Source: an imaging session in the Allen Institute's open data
# When the water stops, the start of a trial still reaches motor cortex but rarely sets off the usual sequence

A mouse earned water by activating one neuron in her motor cortex. She was good at it from the first minute, so this session says little about learning. Its interest lies in two interruptions: twice, for about three minutes, the task ran as usual but the water valve stayed shut.

While water flowed, the start of a trial usually sent a wave of activity through 19 of the 20 recorded neurons, beginning with a few fast cells and ending with a group that accompanied the first licks. Without water, three of the fast cells still answered, but the rest of the wave came seconds late and weakened, or not at all. A single reward brought it back on the next trial. The skill seems to have been intact throughout, and what came and went was probably the readiness to use it.

## The circuit and the experiment

Layer 2/3 of motor cortex combines input from the thalamus and other cortical areas and passes it to the deeper neurons that project to the brainstem and spinal cord. A brain–computer interface gives one of these upper cells a known job. Other work with this task found that mice raise the activity of the chosen cell, the conditioned neuron, within tens of trials, while most of its neighbours change little (Daie and colleagues, 2026 preprint, PMC12991118).

Here, 20 hand-picked cells were imaged 125 µm deep in the primary motor cortex of a four-month-old female, about 19 times a second. She carried the red calcium indicator jRGECO1a in a line that labels mainly excitatory neurons. She had also been injected to label noradrenaline axons from the locus coeruleus, but the signals described here appear to come from cortical cell bodies. Activity is given as the percentage rise above resting fluorescence (ΔF/F), and responses as the change from just beforehand.

Each trial began with the water spout withdrawing, followed 0.18 s later by a go tone. Whenever the conditioned neuron's fluorescence passed a fixed threshold, the spout stepped back towards the mouth. About nine steps within 10 s brought it into position, and a lick then released water. The next trial waited until the neuron had fallen quiet. Spout movement followed this neuron with a delay of 0.1–0.3 s and a correlation of 0.80, against 0.46 for the next best cell.

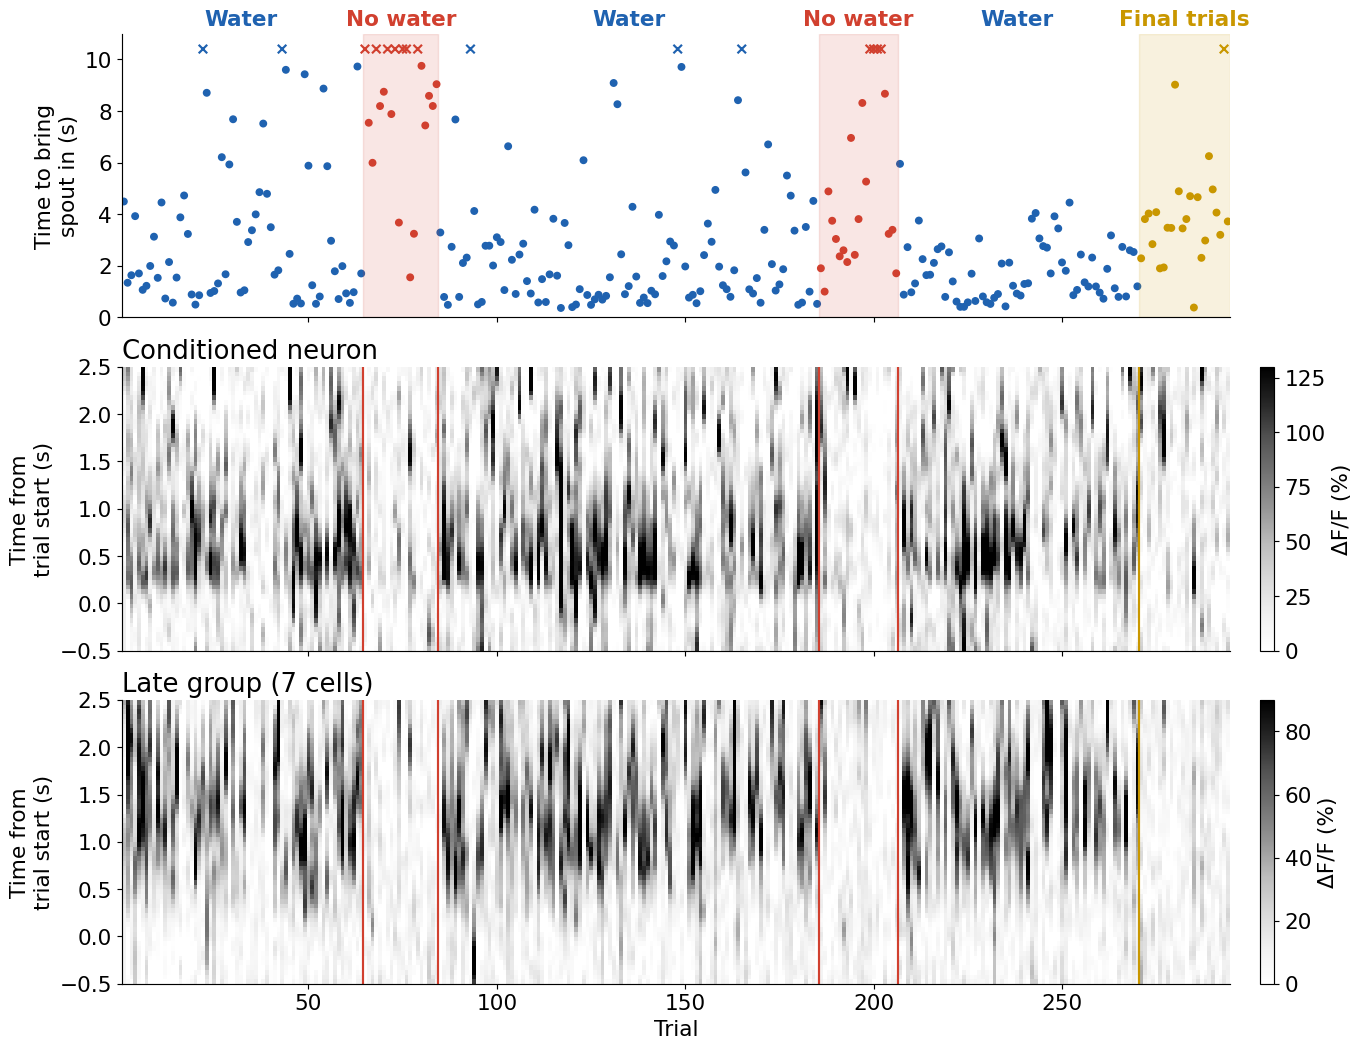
The session held 294 trials in 32 minutes. In the figure, crosses mark failures, and each column of the lower panels is one trial. The valve was shut for trials 65–84 and 186–206, called the dry blocks below. From trial 85 onward, rewarded trials had a valve opening a third longer than at first. The final 24 trials were rewarded but looked different, and are treated separately. All measurements below come from this one session.

## 1. The conditioned neuron sits near the front of a recurring sequence

With water available, the conditioned neuron brought the spout in on 224 of 229 trials, in a median of 1.7 s. It needed no warm-up. The median was already 1.7 s over the first 20 trials, slowed to 3.6 s over the next 24, and was 1.5 s over the 20 before the first dry block. The cell's response to trial start was 57%, 33% and 53% in those periods. Its activity in the second before the spout arrived did grow, from 49% to 64%, but without a steady gain in speed. Either the mouse had learned this cell earlier, or the cell already belonged to a pattern she habitually produced.

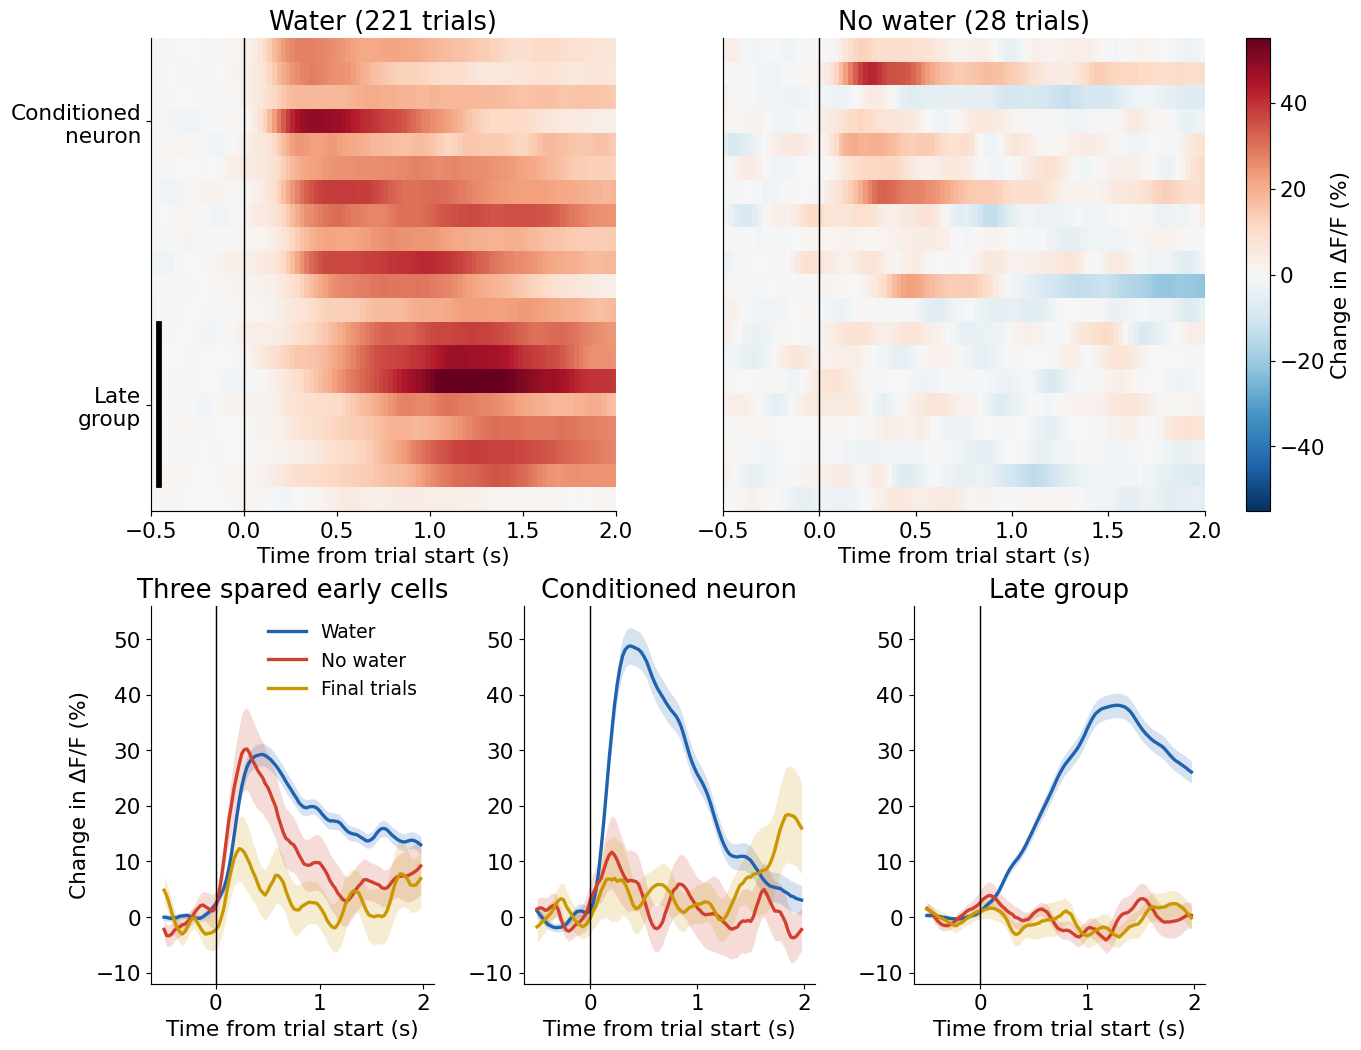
The upper left panel shows that pattern, averaged over trials, with one row per cell. Seven early cells reached half their peak 0.13–0.22 s after the spout began to withdraw. Five followed at 0.26–0.39 s, and a late group of seven at 0.50–0.81 s. One cell barely responded. The order was nearly identical in odd and even trials (rank correlation 0.97) and held across all three periods with water (about 0.9).

The conditioned neuron reached half its peak at 0.16 s and was already rising before the tone. Its trigger was therefore probably the sound or touch of the departing spout, perhaps helped by the predictable rhythm of the trials. This first burst largely settled the trial. The quarter of trials with the largest bursts took a median of 0.8 s, and the quarter with the smallest took 2.9 s.

The sequence could also run without a start signal. When the conditioned neuron burst later in a trial, as it did 59 times, the other cells peaked in much the same order (rank correlation 0.77), with the late group 0.55 s behind. The order probably reflects the stages of one practised action: a quick reaction, the approach of the spout, and a reach with the tongue. It need not be a chain of synapses, because the conditioned neuron also reaches the late cells by moving the spout and prompting the mouse to lick.

## 2. The late group works while water is sought and quietens while it is drunk

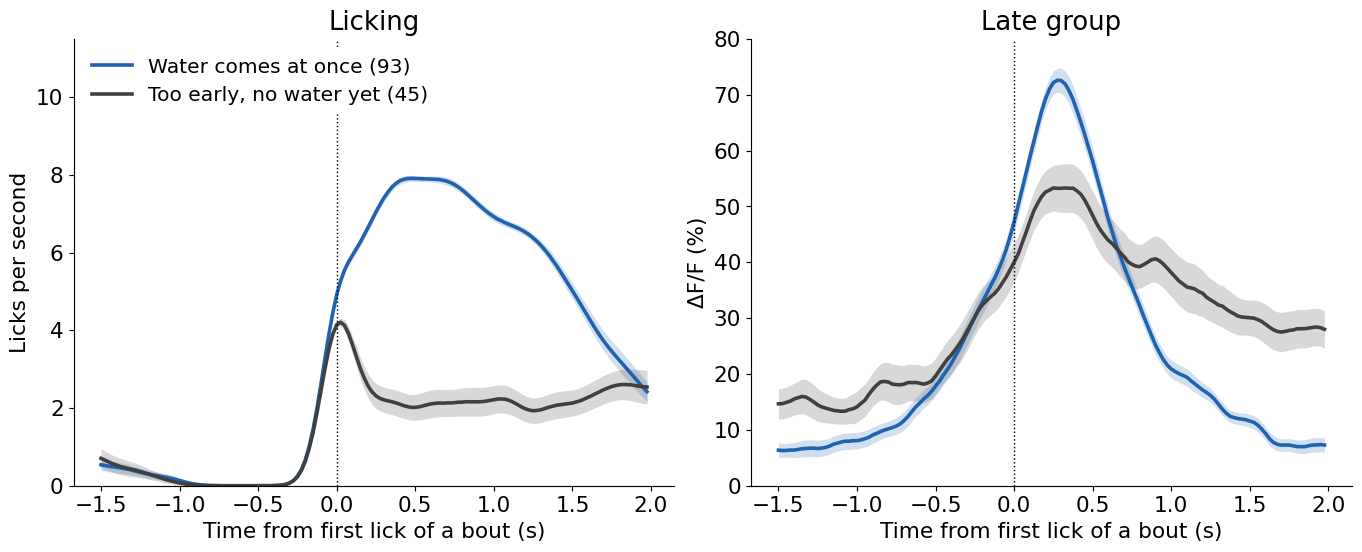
The late group's timing followed the first lick from trial to trial (rank correlation 0.80). It began to rise about half a second before the tongue first touched the spout. When water came at once, it peaked at 73% about 0.3 s into the bout of licking. Around one second in, it had dropped to 21%, although the mouse was still licking seven times a second.

Bouts that began too early, before water was available, showed the reverse relation. The group peaked at 53% and was still at 37% a second in, with only two tongue contacts a second. So these cells neither count licks nor need water to respond. They did not need the conditioned neuron either. In 20 premature bouts with almost no preceding spout movement, the conditioned neuron stayed near rest and the late group still reached 40%.

Drinking was a quiet time for the whole sample. All 20 cells were less active a second after a reward than at the moment it arrived. Water itself was not required for the fall, since the late group also subsided after the brief, fruitless bouts of the dry blocks. Its activity seems to end when the attempt ends.

The late cells also varied together. Around the time of reward, their trial-to-trial fluctuations correlated at 0.30 with each other, and those of the early cells at 0.22. Between the two groups the correlation was only 0.03, though it was higher (about 0.2) just after trial start. These look like two partly separate ensembles. A plausible reading is that the late one helps to aim the tongue or brace the body, and that rhythmic drinking is then left to circuits in the brainstem. Licks that missed the spout were not detected, so some of its activity may accompany unseen reaching.

## 3. Without water, only three early cells reliably answer the start

In the dry blocks, the conditioned neuron's response to trial start fell from 44% to 6%. The late group's fell from 33% to about zero. Of the 19 responsive cells, 16 kept less than a quarter of their usual response. The loss occurred in both blocks, and no arbitrary placement of the blocks elsewhere in the session produced as large a difference. These comparisons use only trials that followed a success, so the spout always withdrew from the mouth in the same way.

Three early cells were spared, as the lower panels of the sequence figure show. Their initial response averaged 26% with water and 25% without, although it faded sooner. The same three were the strongest responders in each dry block taken alone. News that a trial had begun was evidently still reaching this patch of cortex. Timing alone did not determine which cells survived, since the conditioned neuron normally rises just as early.

A similar pattern sometimes occurred with water. On 27% of those trials the first lick took more than 2.5 s, and the conditioned neuron and late group responded with only 10% and 9%, while the spared cells gave 17%. Without water, such slow starts made up 93% of trials, and the median first lick slipped from 1.3 s to 4.8 s. Withholding water seems to turn an occasional lapse into the rule.

The late group was postponed along with the licking, and still peaked at 45% when the mouse tried the dry spout. Bursts of the conditioned neuron in mid-trial fell from 11 to 5 a minute. Those that remained were just as large, but the late group rose by only 28% after them, compared with 49% when water was available.

In other work, a go cue reaches motor cortex through the midbrain and thalamus and switches it from planning to movement (Inagaki and colleagues, 2022, PMC8990337). Stimulating a cerebellar–thalamic input evokes a learned movement in the trained setting but rarely outside it (Dacre and colleagues, 2021, PMC8315304). A similar arrangement would fit here. The spared cells may receive a fairly direct sensory or alerting signal, while the others need a second input that depends on expecting water. That gate could lie in the cortex or upstream of it.

## 4. The success rate hides most of the collapse

Judged by success alone, the dry blocks look like a modest setback: the spout still arrived on 30 of 41 trials, or 73%. Speed tells more. Counting failures as 10 s, the median trial took 8.7 s in the first dry block and 3.8 s in the second.

Some of these successes owed little to the neuron. The threshold lay only about one and a half times the frame-to-frame noise above its resting fluorescence, so the spout crept forward at about 0.6 steps a second even when the cell showed no clear activity. Over a full trial, that supplies roughly six of the nine steps needed. Such quiet periods contributed 8% of the steps with water and 38% without it. The neuron drove the fast trials, but a slow success is weak evidence that the mouse was trying.

## 5. One reward restores the sequence

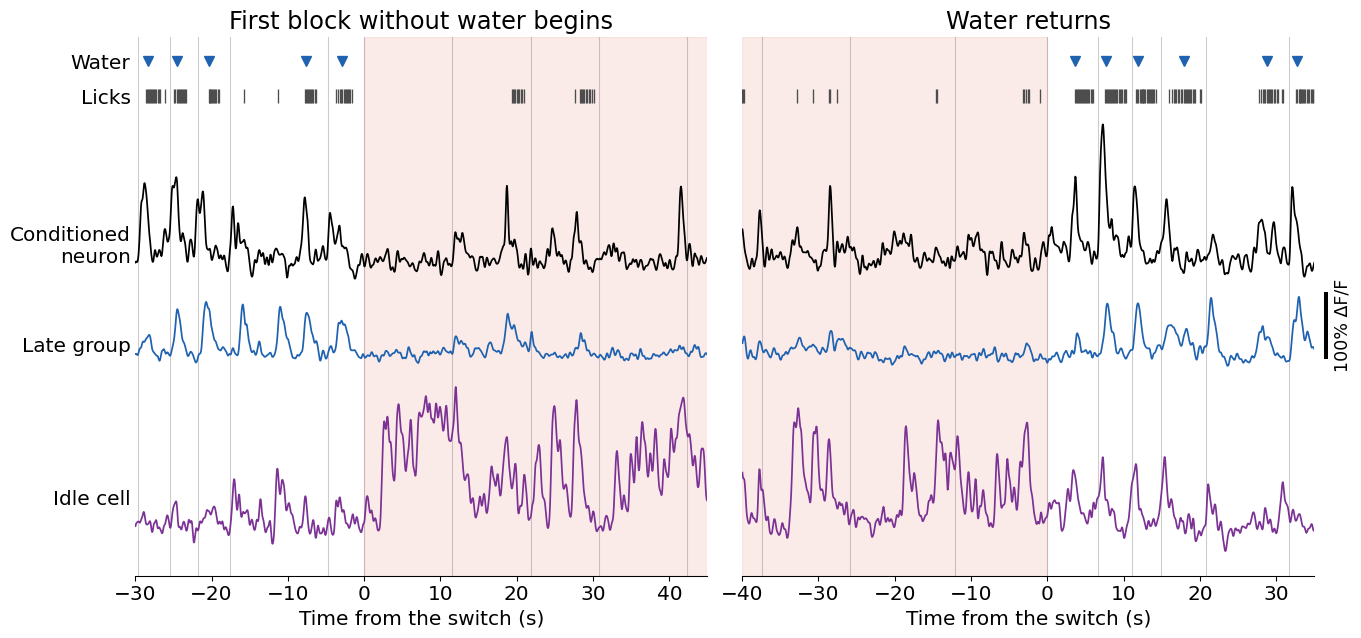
The figure shows the beginning and end of the first dry block, with grey lines at trial starts. On the first trial after the valve was re-enabled, the mouse had not yet tasted water, and the late group hardly responded to the start: 6% after the first block and −5% after the second. She then received one reward. On the very next trial the group responded with 57% and 62%, and the spout arrived in 0.8 s and 0.9 s. None of the 41 dry trials had produced a start response above 27%. The conditioned neuron came back too, though the second time it was already active before the trial began.

There were only two such transitions, but they agree. Recovery within seconds suggests that the connections supporting the sequence were never lost, and that the reward changed an internal state that allows them to be used.

The switch in the other direction is less clear. In both dry blocks, the start response was already missing on the first trial, before any water had been withheld. In the second block this looks like an ordinary late start: the spout arrived in 1.9 s, the late group then burst at full strength, and the next trial took only 1.0 s. In the first block, however, the mouse failed outright and did not lick until 19 s in. About one ordinary trial in ten starts as weakly, so this may be chance, or she may have noticed something when the setting was changed. The session therefore cannot show how many missed rewards turn the response off.

## 6. At the end, the start response fades even though water still flows

After 29 minutes and 224 rewards, the sequence stopped following trial start again. Over the final 24 trials, the conditioned neuron responded with 5% and the late group not at all. The change was abrupt. The neuron's response had waxed and waned without a steady trend, and the preceding 20 trials were still fast, at a median of 1.3 s. The mouse succeeded on 23 of the final trials and still drank, but the median trial took 3.8 s. Even in rewarded bouts of licking the late group now peaked at only 43%, no more than at the dry spout.

This state differed from the dry blocks in two ways. The three spared cells now weakened as well, from 26% to 8%. And the conditioned neuron remained very capable of bursting in mid-trial, doing so about 18 times a minute (19 bursts), compared with 5 a minute without water. The cell was still active and its indicator still worked, but its bursts had come loose from the start of the trial.

Satiety or fatigue could be the cause. As a guess, a thirsty mouse denied water keeps attending to the spout but withholds effort, whereas a nearly sated one stops attending and works at her own pace. Elsewhere, locus coeruleus neurons have been found to raise their background firing when mice ignore cues for reward, though mainly outside the part that projects to the cortex (Nature, 2026, PMC13754599). That makes noradrenaline a candidate for such changes of state, but it was not measured in these traces.

## 7. One cell grows busier without water, and another responds after dry licks

One of the three spared cells, labelled the idle cell in the last figure, ran against the population. Its average activity more than doubled in the dry blocks, from 22% to 49%, while that of the conditioned neuron halved. Longer waits do not fully explain this. During waiting without licking, it averaged 33% when water was available and 58% when it was not. Over spans of ten seconds or so, it rose as the late group fell (correlation −0.56, or −0.26 within the periods with water).

It does not seem to signal missing water as such. It switched on about 2 s into the first dry block, well before the first dry lick. It also averaged 93% through a spontaneous lapse in the middle of a rewarded period, when the conditioned neuron stayed near rest. It may follow a posture or movement that the mouse adopts when she stops working, or it may be released from inhibition when the task ensemble falls quiet.

A second cell produced long plateaus of activity, lasting up to 10 s, whereas the conditioned neuron's bursts rarely exceeded 3 s. It was no more active overall in the dry blocks, but its timing changed. Between one and two seconds after a lick that should have released water, it averaged 55% if none came and 14% if it did. That resembles an error signal. However, it also reached 46% after the rewards of the final trials, and 39% over a run of 27 rewarded trials before the second dry block. Disappointment alone cannot account for it. Waning interest in the spout, or a movement that goes with it, is another possibility.

## What else could explain this

Brain motion matters mainly for the late group. The tissue shifted by about 1.5 µm around each reward, and the late group's activity correlated with that shift at 0.57. An optical artefact is unlikely to be the main cause. Slow drift of 6 µm over the session came with only about an 11% change in these cells' resting brightness, and about 70% of their difference between water and dry trials remained after allowing for motion. Motion accounted for just 5% of the conditioned neuron's variance.

Glow from surrounding axons and dendrites was not removed, and probably adds to the likeness between cells. It cannot readily produce different onset times, three spared cells, or a cell that moves opposite to the rest. The cells were chosen by hand, however, so 19 responders out of 20 is not an estimate for motor cortex as a whole.

The strongest remaining alternative is real movement. Apart from tongue contacts, neither movement nor pupil size was available. The conditioned neuron may be part of a quick movement of the face or forelimb that the mouse makes mainly when she expects water. On either reading, what this neuron delivered to the interface depended far more on the animal's state than on half an hour of practice. The same start signal to the same cell gave a fast, strong response or almost none, and one reward was enough to move it from the second condition to the first.

